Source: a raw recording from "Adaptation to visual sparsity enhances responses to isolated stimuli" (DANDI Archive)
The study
The authors image genetically targeted neurons of the motion-vision pathways in the optic lobe of living, head-fixed Drosophila by two-photon microscopy while the fly views light and dark patterns. They ask whether and how these neurons adapt to stimulus sparsity, that is, whether contrast changes are rare and isolated or dense.

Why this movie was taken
It is one of many recordings across cell types and flies, not chosen for what it shows, so it may be uneventful. Mi1 neurons (ON-pathway medulla cells) express GCaMP6f (brighter = more calcium; genotype listed as +;UASGC6f;R19F01) in a 2-7-day-old female. One optic-lobe plane, excitation 930 nm. Top: fluorescence, background-subtracted, fixed contrast. Bottom: difference from each pixel's median in this clip (grey none, white brighter, black dimmer). First minute of a 7 min recording: 195 frames, each averaging 4 raw frames, about 0.31 s apart, assuming the stated 13 frames/s (the file also carries a conflicting rate of 3). Stimulus identity and times are not recorded; scale is unknown; the view may be rotated or mirrored. Large alignment jumps were undone in 156 raw frames; remaining whole-image jumps are not neural activity. Paired black and white edges may be tissue motion, faint stripes stray stimulus light, speckle photon noise. Bleaching was not corrected.

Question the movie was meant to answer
Does calcium in Mi1 neurons change during visual stimulation, where in the field, when, and in which direction?

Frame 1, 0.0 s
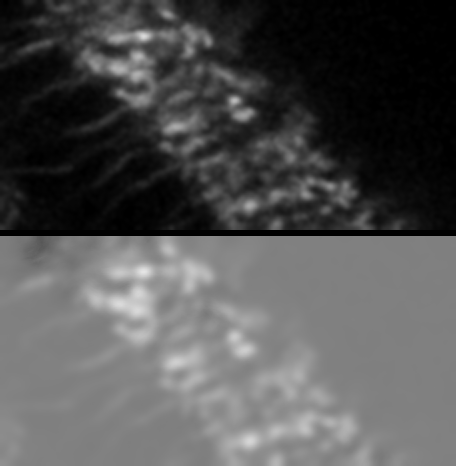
Mi1 neurons are columnar interneurons of the medulla, roughly one for each point in visual space. From other work, each sends a neurite through the medulla with arbors in layers M1, M5 and M9-10. L1 releases glutamate and inhibits Mi1: driving L1 lowers Mi1 calcium in layers 8-10 [PMC6079023]. Because light hyperpolarises L1, a brightness increase relieves this inhibition, Mi1 depolarises and calcium rises. The direct synapse is not the whole story: the glutamate-gated chloride channel is needed in the circuit, but Mi1 keeps its ON response when only Mi1 loses the channel, and GABA contributes too [PMC6845231]. Mi1 then excites T4, the ON motion detectors, probably with acetylcholine. The experiment asks whether this response adapts when contrast changes are rare or dense.

Here GCaMP6f fills a band of clustered varicose arbors, probably neighbouring columns within one synaptic layer. Thin, roughly parallel neurites leave one side of the band, while the other side is nearly empty of Mi1 processes. That arrangement would fit terminals in M9-10 with axons arriving from more distal layers, but the layer cannot be confirmed from this plane.

Nearly all the arbors, and faintly the neurites, are brighter than their median for the clip, most strongly in a few clusters. Mi1 calcium may therefore start elevated across many columns, perhaps from a light onset. Uncorrected bleaching, or an early difference in focus or alignment, could give the same widespread excess, so one frame cannot establish a visual response.

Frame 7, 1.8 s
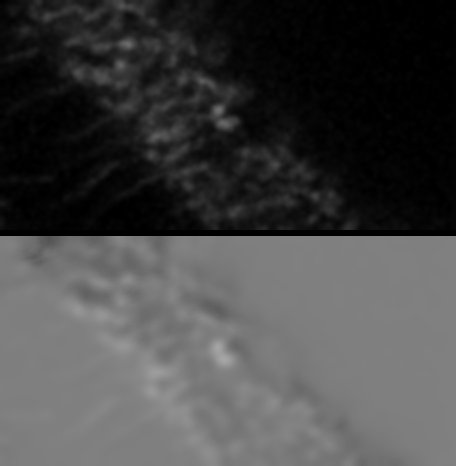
Mi1 calcium rises together across the sampled columns and then drains. Every part of the band peaks at 0.3 s, at roughly two to three and a half times its clip median, then dims steadily; by 1.8 s most arbors are near or somewhat below median and still falling, so the transient is not over. Bleaching cannot explain the initial rise, and the same varicosities and neurites stay recognisable as they dim, so a focus change is now also less likely.

A shared peak across retinotopic columns fits a brightness increase reaching much of the visual field at once, although without stimulus times this is a guess. The columns differ mainly in how they decay: arbors midway along the band, still near their peak at 0.6 s, hold calcium longer than those toward either end. The decline probably combines Mi1 repolarisation, calcium clearance and GCaMP6f's slow unbinding, so it need not indicate adaptation.

One pair of varicosities near the process-free edge remains above median; the dark-and-light edges elsewhere mostly reflect tissue displacement.

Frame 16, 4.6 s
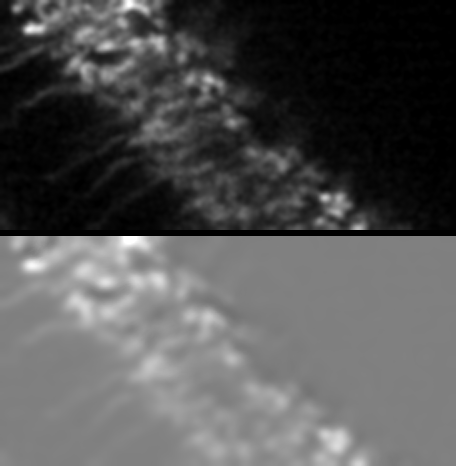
Mi1 neurons fire a second calcium transient, somewhat smaller than the first, which makes a one-off shift in focus or bleaching an unlikely cause of either. Calcium from the first event keeps draining until about 3.7 s, when the whole band sits at roughly half its clip median, well below it. That is probably close to resting calcium rather than active inhibition, because the median includes bright periods.

Within one 0.3 s step, by 4.3 s, arbors along the whole band and their neurites brighten together, while the process-free side stays dark, which argues against stray stimulus light. The rise takes nearly all columns to about one and a half to two and a half times median by 4.6 s, against about two to three and a half times in the first event. This fits Mi1 being quickly released from L1's inhibition by a brightness increase over much of the visual field, then calcium and GCaMP6f recovering slowly.

The columns differ only slightly: by 4.6 s one end is still climbing while several arbors midway along and beyond have levelled off or begun to dim, so their inputs may have changed at slightly different times.

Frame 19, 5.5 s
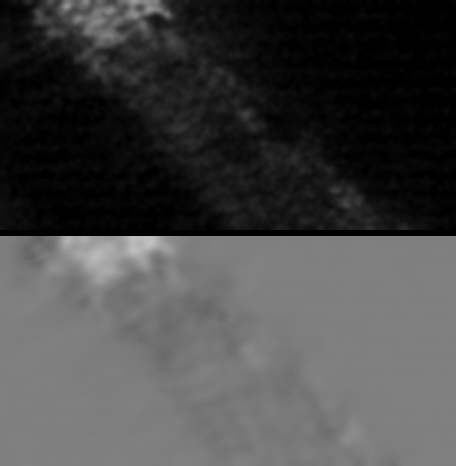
Mi1 calcium falls from its second transient faster than from the first, and from about 5.2 s tissue movement mixes with that decline. By 4.9 s, with varicosities and neurites still recognisable, the midway and far-half arbors have already dropped from nearly twice their median to about median in 0.3 s. Most of the fall therefore precedes the movement and probably reflects Mi1 repolarisation and calcium clearance; a shorter stimulus could explain why it is quicker than the first. The arbors at one end lag, staying about twice their median, consistent with their later rise.

By 5.2 s the arbors smear, and by 5.5 s the band has shifted and its varicosities no longer match, while the neurites have almost vanished. The fly's brain has probably moved partly out of the imaging plane, so the further drop, to a little over half the median, cannot be read as inhibition.

The one end still glows above median. Its columns may still hold raised calcium, as their delay predicts, but different processes now in focus could contribute.

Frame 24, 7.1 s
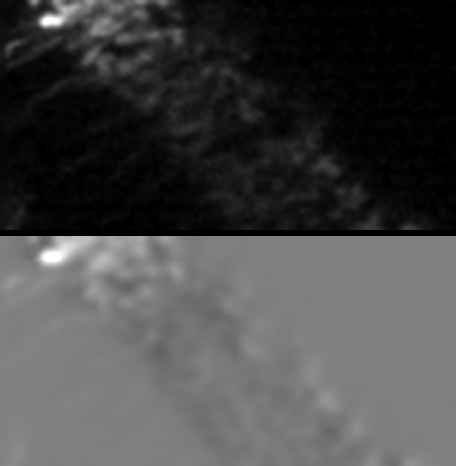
Mi1 calcium is low across most columns until 6.8 s, then begins to rise at one end of the band, probably the start of a third response. As the brain settles back, varicosities sharpen again by 6.2 s and neurites faintly by 6.5 s. Most arbors then sit at only about half to two-thirds of their median, as low as before the second transient, so calcium had probably returned near rest. The end that glowed at 5.5 s loses much of that glow as the tissue resettles, so part of it probably came from other processes moving into focus; arbors there stay modestly raised until 6.5 s.

At 7.1 s a varicosity on the neurite side of that end, recognisable since 6.5 s, brightens about threefold, and nearby arbors rise by about half. The tissue also jumps, which explains the paired edges elsewhere, but sideways movement alone cannot brighten neighbouring arbors together. A local brightness increase relieving L1's inhibition would fit the arbors' rise; a focus change may explain part of the varicosity's larger jump. The remaining columns show no clear rise yet.

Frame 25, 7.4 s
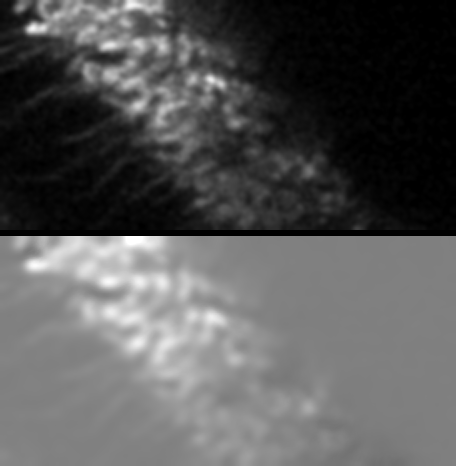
Mi1 calcium now rises along most of the band, confirming a third transient. Within 0.3 s the increase extends from the end that brightened at 7.1 s through the midway arbors. The far end is only modestly above median, so its columns may be responding later or more weakly. The neurites brighten too, while the process-free side stays dark. The tissue has shifted again and the varicosities are sharper, so better focus probably adds to the gain, but these arbors were also fairly sharp and dim before the jump at 7.1 s.

The end that leads here lagged in the second transient. A fixed delay in those Mi1 cells would not reverse the order, so their inputs probably changed in a different sequence, as when bright regions reach different points in visual space. L1's inhibition would then be relieved column by column, though without stimulus times this remains a guess.

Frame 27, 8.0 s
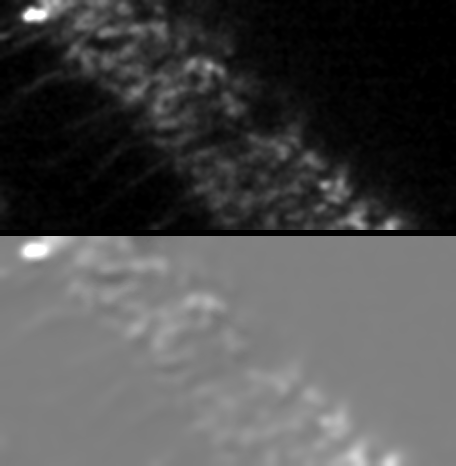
The third Mi1 calcium transient passes along the band from the leading end to the far tip in about half a second. By 7.7 s the arbors at the leading end are already dimming, while the far half, most of it still low at 7.4 s, brightens to about three times its median. So the far columns were late rather than weak. By 8.0 s most arbors from the leading end through the far half have dimmed but stay somewhat above median, and the brightest remaining stretch is the extreme far tip. Tissue movement has brought some of those tip arbors into view, which exaggerates their gain. This order, unlike the near-simultaneous rises of the first two transients, fits a brightness increase crossing neighbouring points in visual space, relieving L1's inhibition in turn, though this is still a guess.

Each column falls to half its peak in about 0.3-0.5 s, faster than in the first transient but much as in the second. The varicosities stay sharp, so blur is not the cause, but a shift in plane could add to calcium clearance.

The varicosity on the leading end's neurite side keeps brightening as its neighbours fade, so focus may explain much of its rise at 7.1 s.

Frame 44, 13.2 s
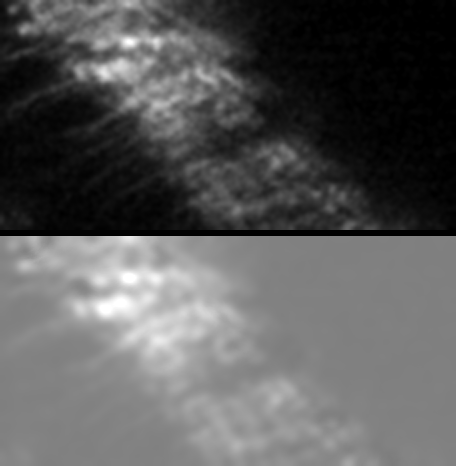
Mi1 calcium stays moderately raised after the third transient, most of all in the leading columns, and a wave then enters from the opposite end. By 8.9 s most of the band is near its clip median, about twice the level before that transient. The leading end climbs from 9.8 to 10.5 s, with only a modest increase midway and beyond. By 11.4 s the strongest signal is two short rows of varicosities just inward, and by 12.3 s these stay about two and a half times median while the arbors around them have eased. They probably belong to one or a few neighbouring Mi1 columns, so local relief of L1's inhibition would fit.

At 12.6 s the far tip alone brightens sharply; by 12.9 s the whole far half is more than three times its median while the leading arbors are still dimming; by 13.2 s the far half is falling and the midway and leading columns are bright. The last frame is smeared, but the first two show recognisable arbors. This reverses the third transient's order, as if brightness crossed the same part of visual space the other way; the stimulus itself is a guess.

The varicosity on the neurite side stays intense to 12.0 s, then fades while the far wave begins and the tissue shifts. It is a poor marker of the shared response.

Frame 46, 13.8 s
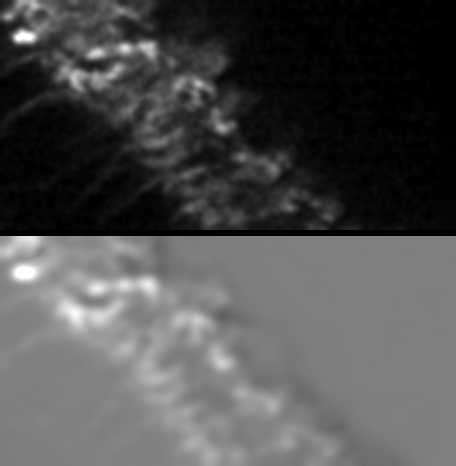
The Mi1 calcium wave that entered at the far tip ends at the leading columns. By 13.5 s the varicosities are sharp again: the far half has fallen to about half its peak or less, while the rows near the leading end are still about two and a half times their median. By 13.8 s those have eased too, without blurring, consistent with calcium clearance once L1's inhibition returns. Columns at both ends have thus each been bright for less than a second. The diffuse glow between varicosities at 13.2 s has gone, so motion exaggerated how evenly the signal was spread then, but not the order. The dark margin along the process-free side marks displacement of the band, not inhibition.

The two bright rows near the leading end remain the strongest group of arbors, curving around a dim core. They could be branches of one Mi1 column or of close neighbours, still carrying the local rise seen before the wave.

The neurite-side varicosity returns at full intensity with the focus, so its loss at 13.2 s was mostly movement. Its persistent brightness may reflect high indicator content or lasting calcium.

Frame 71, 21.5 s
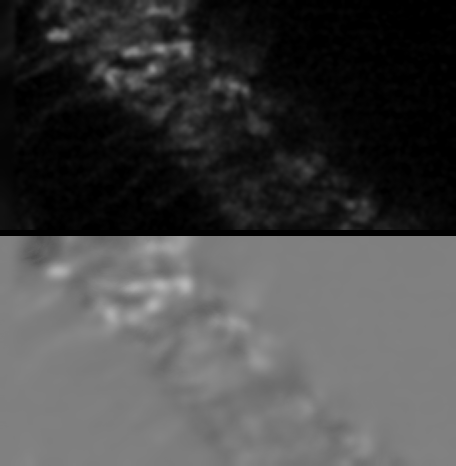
Mi1 calcium changes locally while staying raised, then a wave crosses from the leading columns to the far tip and leaves the whole band low. The midway arbors dim in place to median or below by 15.1 s. By 16.3 s a compact cluster near the far tip brightens to over twice its median while the columns beside it barely change, and the two bright rows near the leading end recover, strengthening to 17.8 s as midway arbors rise modestly. Sharp varicosities make a focus artefact unlikely. Separate columns responding while those between stay quieter fits relief of L1's inhibition at separate points in visual space.

Movement smears the arbors at 19.1 s. By 19.4-19.7 s, in sharp focus again, the leading and midway arbors reach nearly three times median while the inner far half has hardly changed; by 20.0 s the far half follows, and the tip peaks last at about 20.3 s as the leading end fades. The order matches the third transient and reverses that of 12.6-13.5 s, so the direction has alternated, about six to seven seconds apart.

By 21.5 s most arbors are at about 0.7-0.8 of median, below the level held since 8 s. The neurites are also weaker, so a changed plane may contribute, but the loss of raised calcium probably reflects changed input or slow adaptation; this recording cannot say which.

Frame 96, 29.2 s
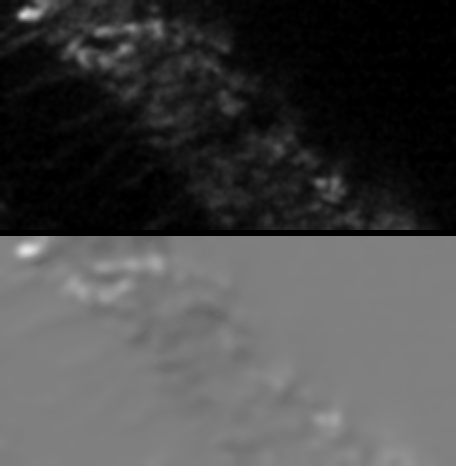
Mi1 calcium is low with small local rises, crossed midway through by a wave from the far tip to the leading end. An arched cluster midway stands out at 22.8 s; by 24.0 s it is faint and the compact cluster next to it, toward the far tip, is brighter. Movement blurs the arbors at 24.9 s.

At 25.2 s the far half rises to about twice its median while the midway columns are still near theirs. By 25.5 s midway and leading arbors brighten, and by 25.8 s the two rows and the arch are brightest while the far half is back near median. Tissue movement clouds the first step, but the later two are sharp enough to recognise the rows and arch. The order repeats 12.6-13.5 s and reverses 19.7-20.3 s. Such regular alternation fits brightness crossing visual space back and forth, relieving L1's inhibition column by column.

From 26.8 s most arbors are again below median and small groups take turns: the arch stands slightly above the far half, an inner far-half cluster brightens by 28.0 s, and by 29.2 s it eases as one nearer the tip brightens. These change in place without blurring, so scattered local input is likely. The two rows stay near or slightly above median, so high indicator content may contribute to their apparent local response.

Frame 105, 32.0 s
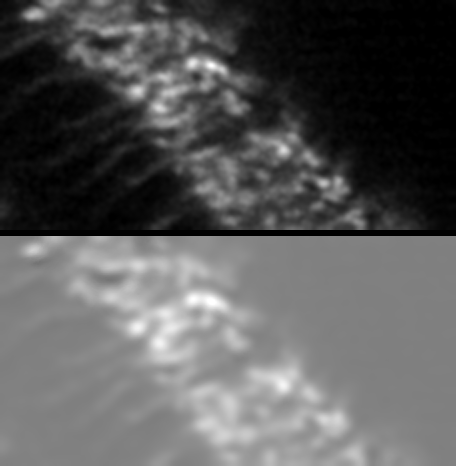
Mi1 neurons switch from scattered local activity to a strong calcium wave that starts at the leading end and within 0.3 s reaches most of the band. At 29.5 s an inner far-half cluster brightens, then fades by 30.2 s as the midway arch rises. Movement and blur then interrupt the view, and most arbors are at or below median at 31.4 s.

At 31.7 s the leading arbors and the two rows jump to over twice their median, the midway ones partly, while most of the far half is still at or below median. By 32.0 s the leading end is already falling, the midway arbors peak and the far half reaches about three times median, with the neurites brighter too. These varicosities were recognisable and dim at 29.2 s, so refocusing is not enough to explain the gain. The order matches the third transient and 19.7-20.3 s, and follows an opposite wave at 25.2-25.8 s, so brightness is probably crossing neighbouring points in visual space and relieving L1's inhibition in turn.

The two rows peak with the leading columns, so they share the travelling response as well as showing their own slower one. The neurite-side varicosity brightens at 31.7 s but has dropped again by 32.0 s, while the midway and far columns are still rising.

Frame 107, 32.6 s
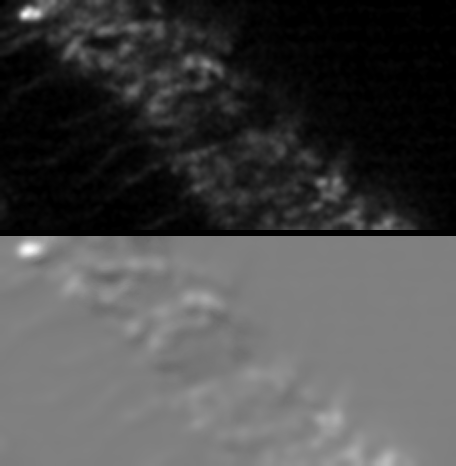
The Mi1 calcium wave finishes at the far tip and ends within about 0.6 s. By 32.3 s arbors from the leading end through most of the far half have dimmed sharply, while the extreme tip, weaker at 32.0 s, is at its brightest, over three times its median; by 32.6 s it is falling too, and the leading, midway and inner far-half columns are close to median. This completes the leading-to-far order begun at 31.7 s and supports brightness crossing neighbouring points in visual space.

The third transient had the same late tip and rapid fall, as did the wave at 19.7-20.3 s, which may mean a similar stimulus recurred about every twelve seconds. A brief brightening, followed by renewed inhibition from L1 and calcium clearance, would explain the short response. Varicosities stay sharp and recognisable, so blur is not the cause, but a small tissue shift could exaggerate both the tip's gain and the loss elsewhere.

The neurite-side varicosity again brightens as its neighbours fade, as at 8.0 s, so a recurring plane shift may accompany these events.

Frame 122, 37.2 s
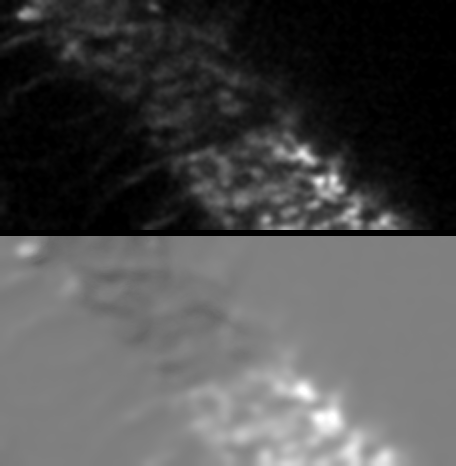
Mi1 neurons end a quiet, patchy spell with a strong calcium rise confined to the far half of the band. The far tip's response drains by 33.2 s, and then small groups of columns take turns. The cluster beside the arch brightens at 34.2 s and, with a midway ring, more at 35.1 s, when movement also clouds the view; two far-half clusters rise weakly at 35.7 s, and the arch rises at 36.3 s.

At 36.9 s only the extreme far tip brightens. By 37.2 s the far-half arbors, dim but recognisable 0.3 s earlier, are two to four times their median, and a neurite entering them is also clearer. The midway and leading arbors stay at or below median. Such a sharp division between neighbouring columns argues against a whole-brain shift. It fits brightness covering one region of visual space and relieving L1's inhibition there. Because the tip led, the edge is probably arriving from the side opposite to the third transient, as it did at 12.6 and 25.2 s.

The two rows now fall below median, so their earlier persistent excess was not indicator content alone.

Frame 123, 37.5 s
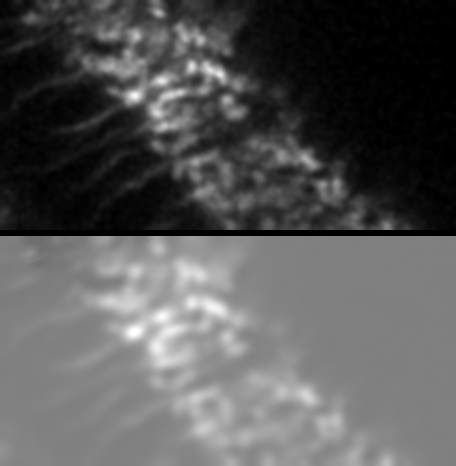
Mi1 calcium now rises through the midway and leading columns while the far tip is already falling, so the response confined to the far half at 37.2 s was the early part of a travelling one. Within 0.3 s, midway arbors that were dim but recognisable go from median or below to the brightest in the band, and the neurites entering them brighten too. The far tip and the clusters by the process-free edge lose much of their signal, whereas the inner far-half arbors hold fairly steady, as expected if they lie between rise and fall.

This order reverses the third transient and the wave at 31.7-32.3 s, and repeats those at 12.6-13.5 and 25.2-25.8 s. It fits an edge or bar of brightness crossing visual space the opposite way, relieving L1's inhibition column by column; the stimulus itself remains a guess.

The neurite-side varicosity drops sharply as its neighbours rise. A small plane shift may therefore add to some changes, but cannot easily explain this ordered handover.

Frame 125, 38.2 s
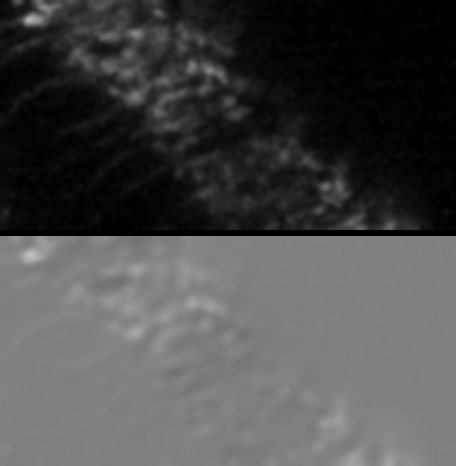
The Mi1 calcium response finishes its passage along the band, ending at the leading columns. By 37.8 s the far-half arbors have dimmed strongly and the midway ones partly, while arbors and neurites at the extreme leading end brighten slightly or hold. By 38.2 s these leading arbors have faded too, leaving the inner far half near median and midway through leading columns only modestly raised. This completes the far-to-leading order and supports brightness crossing neighbouring points in visual space.

As in the third transient and at 32.6 s, the fall takes well under a second. Calcium clearance after L1's inhibition returns would fit, as behind a narrow bright bar, but Mi1's own transient response to a lasting step could look similar. The varicosities stay sharp in place, so blur is not the cause.

The neurite-side varicosity brightens by 37.8 s and stays intense as its neighbours fade. That repeats its earlier pattern, so a plane shift may contribute, and perhaps also to the far-tip cluster's residual signal.

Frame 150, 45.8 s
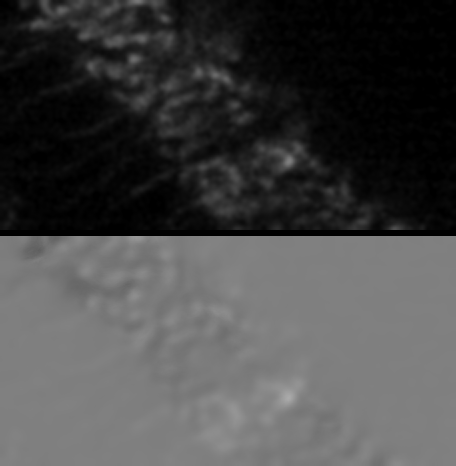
Mi1 calcium shifts among small groups of columns while building up slowly, then a wave passes from the leading and midway columns to the far tip. At 39.4 s the midway and inner far-half arbors are modestly raised while the leading end is low. Two clusters near the far tip then brighten and stay raised to 41.8 s, though movement at 40.6 s clouds that step. By 43.4 s the midway arch is over twice its median in place while the far half is near median, so L1's inhibition was probably relieved at separate points in visual space.

By 44.0-44.3 s the leading and midway columns peak, the arch gaining little because it was already bright; at 44.6 s the far half peaks as the leading end falls, and by 44.9 s only the far half and its tip are still clearly raised. The arch's head start blurs the first step, but the later handover matches the third transient and 31.7-32.3 s and reverses 37.2-38.2 s, again as if brightness crossed visual space in alternating directions.

By 45.8 s most arbors are near or below median, leaving one inner far-half cluster raised and a neighbouring ring weakly so. Here the neurite-side varicosity does not rebrighten as its neighbours fade, breaking its earlier pattern. A tissue shift may deepen the fall.

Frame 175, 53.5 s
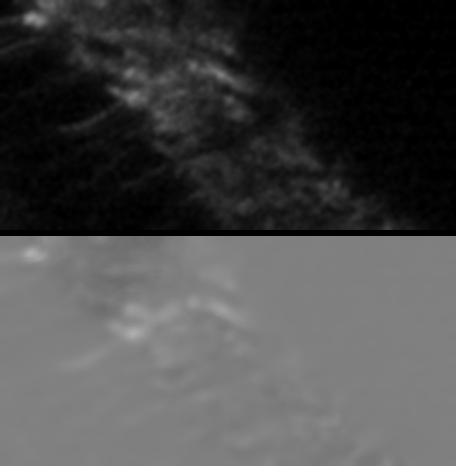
Mi1 neurons go from scattered local activity to another wave, now from the far tip to the leading columns, then return to a low level. At 47.1 s the midway arch brightens together with far-half arbors by the process-free edge. By 48.3 s the arch is back below median, while a small ring near the far tip has risen. These separate groups fit local relief of L1's inhibition at different points in visual space.

At 49.5 s the far tip and far-half arbors brighten while the midway arbors are near median. By 49.8 s the inner far half peaks at over twice its median, the arch is rising and the tip is already fading, which is why it then looks weakest. By 50.2 s the leading columns are brightest, and by 50.5 s little else is raised. The varicosities and neurites brighten strongly in place, so this is calcium rather than blur. The order repeats 37.2-38.2 s and reverses 44.0-44.9 s. By 51.1 s most arbors are at or below median. The neurite-side varicosity is bright again by then, so a plane shift may contribute.

At 53.5 s the arch, a nearby cluster and a neurite leading to it stand out, perhaps another local response, but smearing and displacement make this uncertain; the leading end's dimming is equally ambiguous.

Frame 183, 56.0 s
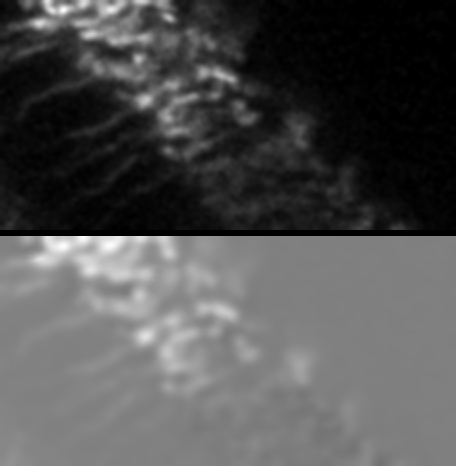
Mi1 neurons pass from local activity among a few columns to a strong calcium rise in the leading and midway columns only. As the brain settles at 53.8 s, the arch stays above median and much of the leading end stays slightly below, so neither was just smearing at 53.5 s. From 54.5 to 55.1 s a midway ring and a paired cluster near the process-free edge brighten with the arch. By 55.7 s the ring and pair fade as an inner far-half cluster peaks, consistent with local relief of L1's inhibition at separate points in visual space.

Within 0.3 s, by 56.0 s, recognisable leading and midway arbors and their neurites brighten sharply, while most of the far half stays at or below median. This mirrors 37.2 s and resembles the third transient's start, so brightness may be entering visual space from the leading side; no sweep is visible yet. The neurite-side varicosity stays bright rather than opposing its neighbours, which makes a plane shift a weaker explanation.

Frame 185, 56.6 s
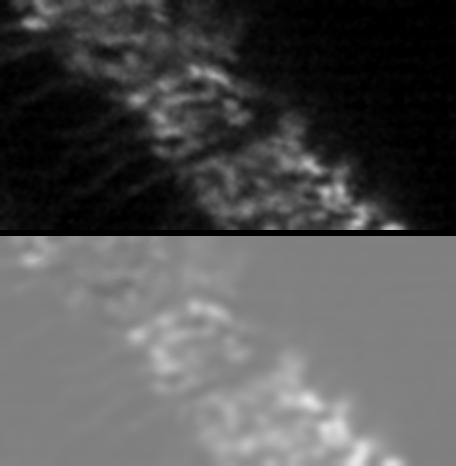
Mi1 calcium now sweeps from the leading columns to the far tip, confirming the direction suspected at 56.0 s. By 56.3 s the leading arbors are already fading, the midway ones peak and the inner far half rises steeply from near median. By 56.6 s the leading end is close to median, the midway and inner far-half arbors are dimming and the extreme tip is brightest. The neurites follow the same order, with those entering the midway and inner far-half columns brightening as the leading ones dim, then fading.

The order matches the third transient and reverses that of 37.2–38.2 s, so these columns respond to both sequences. This fits an edge or bar of brightness relieving L1's inhibition point by point, and Mi1 not being direction-selective; from other work, that selectivity arises in T4.

The tissue shifts slightly by 56.6 s and the neurite-side varicosity again outlasts its neighbours, but a plane shift cannot easily produce this ordered handover.

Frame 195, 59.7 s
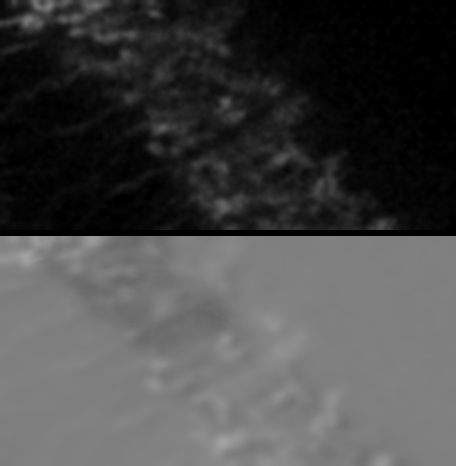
Mi1 neurons finish the sweep and return near rest, followed by only weak, patchy calcium changes. By 57.2 s the far half has lost most of its signal, with a faint remnant at the extreme tip, and by 57.5 s nearly all arbors are at or slightly below median. They dim in place with their varicosities still recognisable, so the fall probably reflects L1's renewed inhibition plus calcium clearance, as after the earlier sweeps.

From 58.8 to 59.1 s the paired midway cluster, arbors on the neurite side and an inner far-half cluster rise modestly. This could be local relief of inhibition, but the neurites sharpen and the tissue drifts too, so a plane change may explain part of it.

By 59.7 s the arch's varicosities no longer match and its region is below median, while other arbors and neurites appear at the leading end. The brain has probably moved, so neither change can be read as inhibition, adaptation or a new response.

